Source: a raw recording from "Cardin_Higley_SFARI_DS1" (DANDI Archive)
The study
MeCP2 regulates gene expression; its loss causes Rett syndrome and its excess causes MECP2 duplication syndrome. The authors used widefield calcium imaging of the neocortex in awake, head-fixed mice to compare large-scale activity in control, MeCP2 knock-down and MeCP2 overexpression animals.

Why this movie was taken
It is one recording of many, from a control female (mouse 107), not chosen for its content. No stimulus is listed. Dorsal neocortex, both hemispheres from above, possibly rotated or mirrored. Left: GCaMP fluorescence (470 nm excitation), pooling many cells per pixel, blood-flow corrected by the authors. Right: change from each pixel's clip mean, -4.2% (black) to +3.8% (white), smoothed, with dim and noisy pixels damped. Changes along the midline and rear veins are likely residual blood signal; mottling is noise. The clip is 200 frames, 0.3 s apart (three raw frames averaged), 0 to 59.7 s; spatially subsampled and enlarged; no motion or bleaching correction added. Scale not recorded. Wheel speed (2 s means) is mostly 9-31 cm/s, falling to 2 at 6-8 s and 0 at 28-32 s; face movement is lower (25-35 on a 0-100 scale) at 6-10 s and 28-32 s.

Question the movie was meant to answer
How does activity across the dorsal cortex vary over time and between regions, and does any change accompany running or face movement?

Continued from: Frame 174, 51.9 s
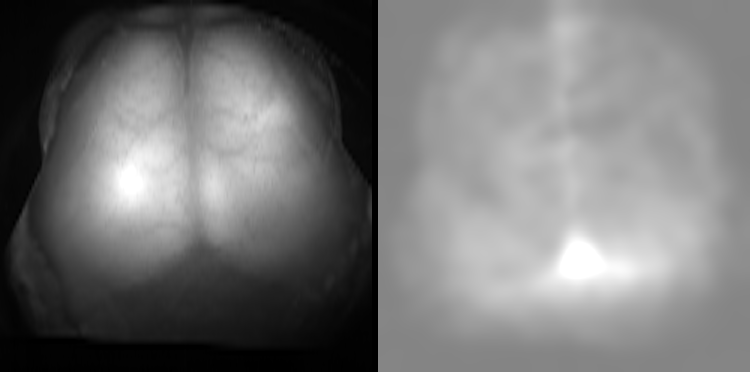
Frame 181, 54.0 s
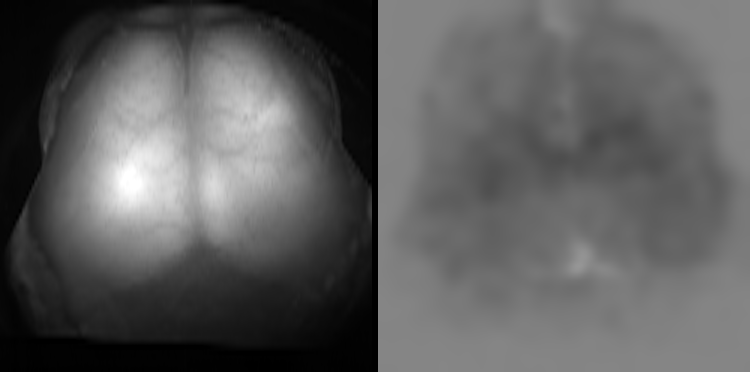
Neurons in both hemispheres probably fire together in one of the clearest bursts here. By 52.5 s, paired foci appear in posterolateral cortex, farther out and farther back than those at 37.8 s, with a weaker, more medial pair, one of which overlies the brightest resting patch. The neuron-free rear junction is then low, so venous spread cannot explain them, and the closely mirrored layout argues against a brain shift. Sensory input shared through thalamus and callosum fits, perhaps from whiskers, body or sound; without an area map it cannot be assigned. By 52.8 s the foci persist and frontomedial cortex joins. In other mouse work, sensory cortex recruits frontal motor areas, but 0.3 s is long for direct conduction, and the anterior midline vessel may contribute.

The foci fade at 53.1 s and are gone by 53.4 s, consistent with input ending and calcium being cleared. A low follows at 53.4-53.7 s while the junction is bright, stronger opposite the brightest resting patch, and becomes broadly bilateral and about 1% deep by 54.0 s, when the junction has returned near average. The opposite sign at first makes reduced firing credible, perhaps as recurrent drive wanes or inhibition follows the burst. No behavioural low is listed; running is still at 23 cm/s.

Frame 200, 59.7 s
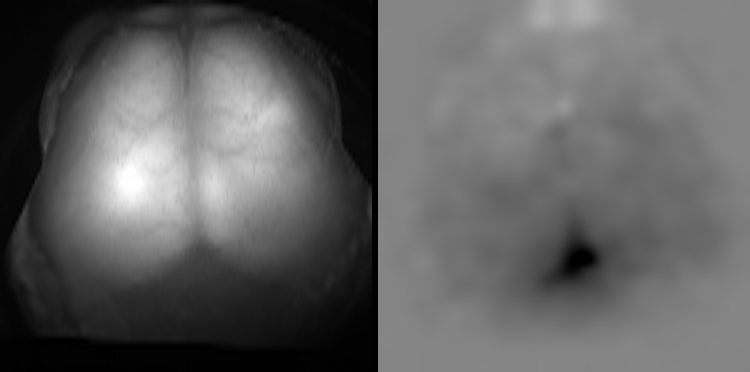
Neurons in mid-length cortex probably fire less on one side and then the other as the clip ends, beneath large vascular swings. The asymmetry is strongest at 57.6 s, when mid-length cortex on the brightest resting patch's side is low and frontolateral cortex across the midline rises about 1.5% above average, at the site of the 3.6 and 18.9 s foci. At 57.9 s two lows remain on that side, and by 58.8 s they have gone and lateral cortex across the midline is mildly low instead. The neuron-free rear junction is bright in all three states, so venous spread alone cannot explain the switch, and the brain shows no measurable sideways shift. Changing limb or whisker input therefore fits better, though the later low is only about 0.5%.

The preceding low outlasts the junction's reversal, persisting at 54.9 s, which supports reduced firing. The 55.8 s rise is strongest posterolaterally on the brightest patch's side, but accompanies a venous increase and is less secure. By 59.7 s the junction is deeply negative and posterior cortex mildly low, with frontal cortex near average, so silencing there cannot be inferred. Wheel speed dips from 23 to 15 cm/s in the 56-58 s average and then reaches 30. Across this minute, activity is lower when the mouse nearly stops, but speed does not predict the changes within running.

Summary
Cortical neurons driven by thalamic, callosal and local input admit calcium as they fire, and GCaMP reports the pooled result for each patch of cortex. In this awake control mouse, activity probably changed on two scales. First, paired mid-length patches, possibly limb and trunk sensorimotor cortex, sank about 1% below the rest of cortex in only three episodes: 0-1.2 s, 6.9-9.3 s and 27.3-32.1 s. The last two accompany slowing or stopping, and the first has almost the same layout, so the mouse may have been standing then too. The same region rose 1% above its surroundings after the stop (32.7-35.1 s). Second, local foci lasting about a second appeared during running: frontolateral on one side at 3.6, 18.9-20.1 and 57.6 s, lateral pairs at 37.8-38.4 s, and four mirrored foci farther back at 52.5-52.8 s. Superimposed on this, the neuron-free rear venous junction swung repeatedly, sometimes within 0.3 s (1.2, 20.4, 32.4 s). The brain showed no measurable sideways movement. Large draining and dural veins lose blood when mice start walking (PMC11931294), which would brighten the junction as seen. Many whole-cortex jumps are therefore uncertain as firing.

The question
The movie answers this partly. Activity varies over time and between regions: local patterns that disagree with the veins (3.6, 8.1, 37.8-38.4, 52.5 s) are the best evidence, whereas abrupt global changes shared with the veins (1.2, 16.5, 21.6, 32.4 s) are not secure. Activity does accompany behaviour: in 2 s averages, mean cortical signal correlates with wheel speed (r about 0.63) and face movement (0.48). This is mainly a difference between near-stopping and running; without the five slowest averages the wheel correlation falls to about 0.2. The venous junction follows wheel speed more closely (0.80), and once its share is removed almost none of the whole-cortex correlation with speed remains, so the neuronal part is unproven. In a second recording of this mouse the paired patches lay about 0.5% below the rest of cortex when it was slow and 0.5% above when it ran; another control mouse showed the same direction, more weakly. Weaker lows during running (12.6, 50.7, 54.0 s) did not reproduce the deep paired pattern. Running and face movement fall together, so their effects cannot be separated. One control animal says nothing about MeCP2.

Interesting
1. The paired mid-length patches mark the difference between standing and running more than other cortex does. In other mice, limb somatosensory areas best distinguish these states (PMC10986998). I am moderately sure the patches are neuronal, because they also change against the veins, but unsure of their identity. Mapping limb responses, and a fluorescent control without calcium sensitivity, would test this.

2. Dominance passes between hemispheres at 37.8-38.4 s, and lows do so between 57.6 and 58.8 s. Over 0.6-1.2 s this is too slow for callosal conduction alone, and no sideways brain shift explains it, so it could follow alternating limb or whisker input. My confidence is moderate for the first switch and low for the second, whose later low is small. Paw and whisker video at full frame rate could test it.

3. A broad low follows the mirrored burst within about 1 s (52.5-54.0 s), beginning while the rear junction is bright. Inhibition or fading recurrent drive could cause it, but this is one event and my confidence is low. Averaging many bursts, with interneuron imaging or electrical recording, would test it.

